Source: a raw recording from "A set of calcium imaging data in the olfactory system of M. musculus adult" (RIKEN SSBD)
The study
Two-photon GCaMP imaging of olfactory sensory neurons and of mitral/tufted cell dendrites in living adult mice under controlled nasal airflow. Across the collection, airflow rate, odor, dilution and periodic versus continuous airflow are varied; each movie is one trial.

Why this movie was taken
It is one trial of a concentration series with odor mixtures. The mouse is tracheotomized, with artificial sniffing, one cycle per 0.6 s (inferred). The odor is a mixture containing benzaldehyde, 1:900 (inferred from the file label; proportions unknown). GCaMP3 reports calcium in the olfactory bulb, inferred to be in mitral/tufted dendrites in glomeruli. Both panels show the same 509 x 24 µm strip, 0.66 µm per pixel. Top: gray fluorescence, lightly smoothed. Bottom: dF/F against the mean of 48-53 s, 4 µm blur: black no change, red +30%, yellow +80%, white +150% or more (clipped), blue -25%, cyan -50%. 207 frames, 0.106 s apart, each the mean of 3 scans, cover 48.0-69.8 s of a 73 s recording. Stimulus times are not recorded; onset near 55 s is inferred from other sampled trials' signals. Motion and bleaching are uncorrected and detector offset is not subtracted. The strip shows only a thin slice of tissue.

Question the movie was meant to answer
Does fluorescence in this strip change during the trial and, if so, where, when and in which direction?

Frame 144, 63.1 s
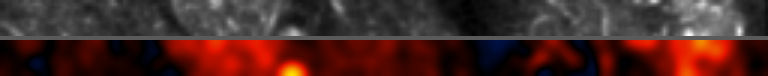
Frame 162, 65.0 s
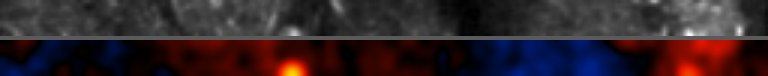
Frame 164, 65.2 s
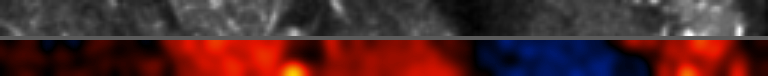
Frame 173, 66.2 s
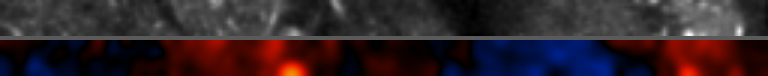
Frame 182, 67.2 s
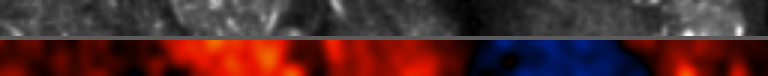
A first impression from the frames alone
Strongest-responding tuft falls below baseline and loses its airflow pulse, while neighbours keep theirs. Frames: after peaking near 130%, this tuft decays through baseline by about 64 s and stays 5-9% below it to the end, filling its former response area. Its roughly 3% pre-odor sniff pulse is under 1%. The first and second tufts keep pulsing and the tissue on both sides is above baseline, so field-wide bleaching or movement is a poor explanation. From the notes, the weaker response at 1:2700 is followed by return to baseline and a pulse. Inference: strong drive silences this glomerulus's resting and airflow-evoked activity, through sensory adaptation, presynaptic GABA-B inhibition, local inhibition or a postsynaptic afterhyperpolarization.

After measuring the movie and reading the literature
A strongly driven smell unit goes quiet afterwards
In one mouse, after two strong-odor trials a single glomerulus (a smell-processing unit in the brain) dimmed below its resting level and nearly stopped following puffs of air for several seconds, while three neighbours followed them more strongly than before; a weaker odor did this only briefly.

The tests that would name the cause could not be run: no blank-air trial, sensory-terminal images or drug. Everything below concerns one glomerulus in one mouse over three trials.

Each sniff of clean air makes mitral/tufted dendrites flicker, a signal usually traced partly to the mechanical sensitivity of sensory neurons. After a strong odor this tuft largely loses it.

In the main trial (benzaldehyde mix, 1:900) the tuft reaches +121%, decays after about 61 s, crosses baseline at 63.8 s and stays at -8 to -5%; resting variation is 1.1%. The dip covers every pixel of the tuft and mirrors its response map. The sniff pulse falls from 3.15% to under 0.5%, then creeps back towards 1.2%. A full pulse added to the same falling trace is recovered at 3.0-3.8%, so the loss is real. Movement is at most 0.1 um, and averaging three scans leaves 5.7 frames per sniff.

The lasting form appears in 2 of 3 trials, with the pulse at 24% and 18% of its former size. At 1:2700 the tuft dips briefly to -6.6% with the pulse at 13%, then recovers. In the two strong trials the pulse is gone while fluorescence is still about 10% above baseline. The likely order is that rhythmic input stops, calcium drains, and the level settles low because resting drive is missing too. In the weak trial the two cannot be separated.

Three neighbours pulse 1.3-2.4 times more strongly after odor in the strong trials, but not as a group in the weak one (0.83-1.42). Several measurements speak against a simple or unique effect. The first tuft rises by 108-109% and ends with a doubled pulse in those trials. Across 12 tuft-trials, response size does not predict the later level (rho -0.18, p 0.57). Milder dips with smaller pulses occur in tufts 1 and 2, including tuft 2 at -12% during late odor. Full collapse is limited to the late tuft, 3 of 12 tuft-trials.

Reduced input is the best account (about 45%), with sensory adaptation the leading form. The nearest opened paper attributes post-odor weakening to sensory neurons, though it found uniform weakening. Inhibition from active neighbours remains a real rival (about 25%). Blood or pH changes may deepen the dip but cannot erase the pulse.

Post-odor adaptation and suppression are known. What I did not find in print is loss of the odor-free airflow pulse in one glomerulus while neighbours gain, but the likely source paper was unreadable. A real, modest, new case of a known kind.

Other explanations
1. Inhibition from neighbouring glomeruli, about 25%. For: in both strong trials neighbours are above baseline with enlarged pulses while this tuft is quiet; tuft 2 shows the mirror image in trial 41. Against: in trial 38 it recovers while tuft 5 is still raised. Untested.
2. Afterhyperpolarization or recurrent inhibition of the mitral/tufted cells, about 15%. For: confined to driven territory. Against: lasts over 6 s; absent in tuft 1 in 2 trials. Untested.
3. Residual odor or a mixture component inhibiting these receptors, about 10%. For: tufts 2 and 5 rise again after 61 s, so odor clearance may be slow. Against: the same mixture excited this tuft. Untested.
4. Blood-volume absorption or acidification: may deepen the dip, but a 7-16% dimming cannot remove 76-82% of the pulse. Under 5% as full cause.
5. Bleaching, drift, focus, display: under 2%. Dip is map-shaped, opposite to neighbours, shift at most 0.1 um, and the pulse is normal before odor in all 3 trials. Offset changes size, not sign.
RAW-DATA HANDLING. Averaging 3 scans still gives 5.7 frames per sniff and is the same before and after, so it cannot remove the pulse. The 24-um strip shows only part of the glomerulus. The cut at 69.8 s hides full recovery. The 4-um blur cannot make a 70-um dip.

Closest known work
NEAREST OPENED: PMC4585128, mouse GCaMP2 glomeruli; 30 s of odor weakens later odor responses for minutes, attributed to sensory-neuron adaptation. Left as new: resting level and odor-free pulse in one glomerulus after a shorter stimulus, lost while neighbours gain in 2 of 3 trials.
PMC8059884 (opened): suppressed mitral/tufted calcium accompanies glutamate below baseline. Differs: no post-odor airflow-pulse test in the passages read. Cites Lecoq 2009 (PMC6666444), not available.
PMC7378796 (opened): sniff-locked GCaMP signal without odor, partly attributed to mechanosensation. Differs: no post-odor loss in the passages read.
PMC6597857 (opened): artificial inhalation, clean-air responses and suppression. Differs: no post-odor silencing in the passages read.
PMC4672005 (opened): odor adaptation in mitral/tufted spikes; cites Patterson 2013 on odor afterimages (PMC3761593, not available), which probably covers post-odor states (recall, a lead only).
PMC3610170 (opened): mitral/tufted GCaMP2 time courses; no undershoot in the passages read.

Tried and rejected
Rejected: drift and sniff-locked movement; duplicates and saturation; failure to detect a pulse on a falling trace (injection control); the dip as cause of pulse loss in 2 of 3 trials; complete permanence; no dip at 1:2700; response size as predictor across 12 tuft-trials. Could not be run: blank air, unexcited trials, sensory terminals, drugs; trial 42 not in the list. Ten searches found no direct report; Iwata 2017, Connelly 2015, Patterson 2013 and Lecoq 2009 could not be read.

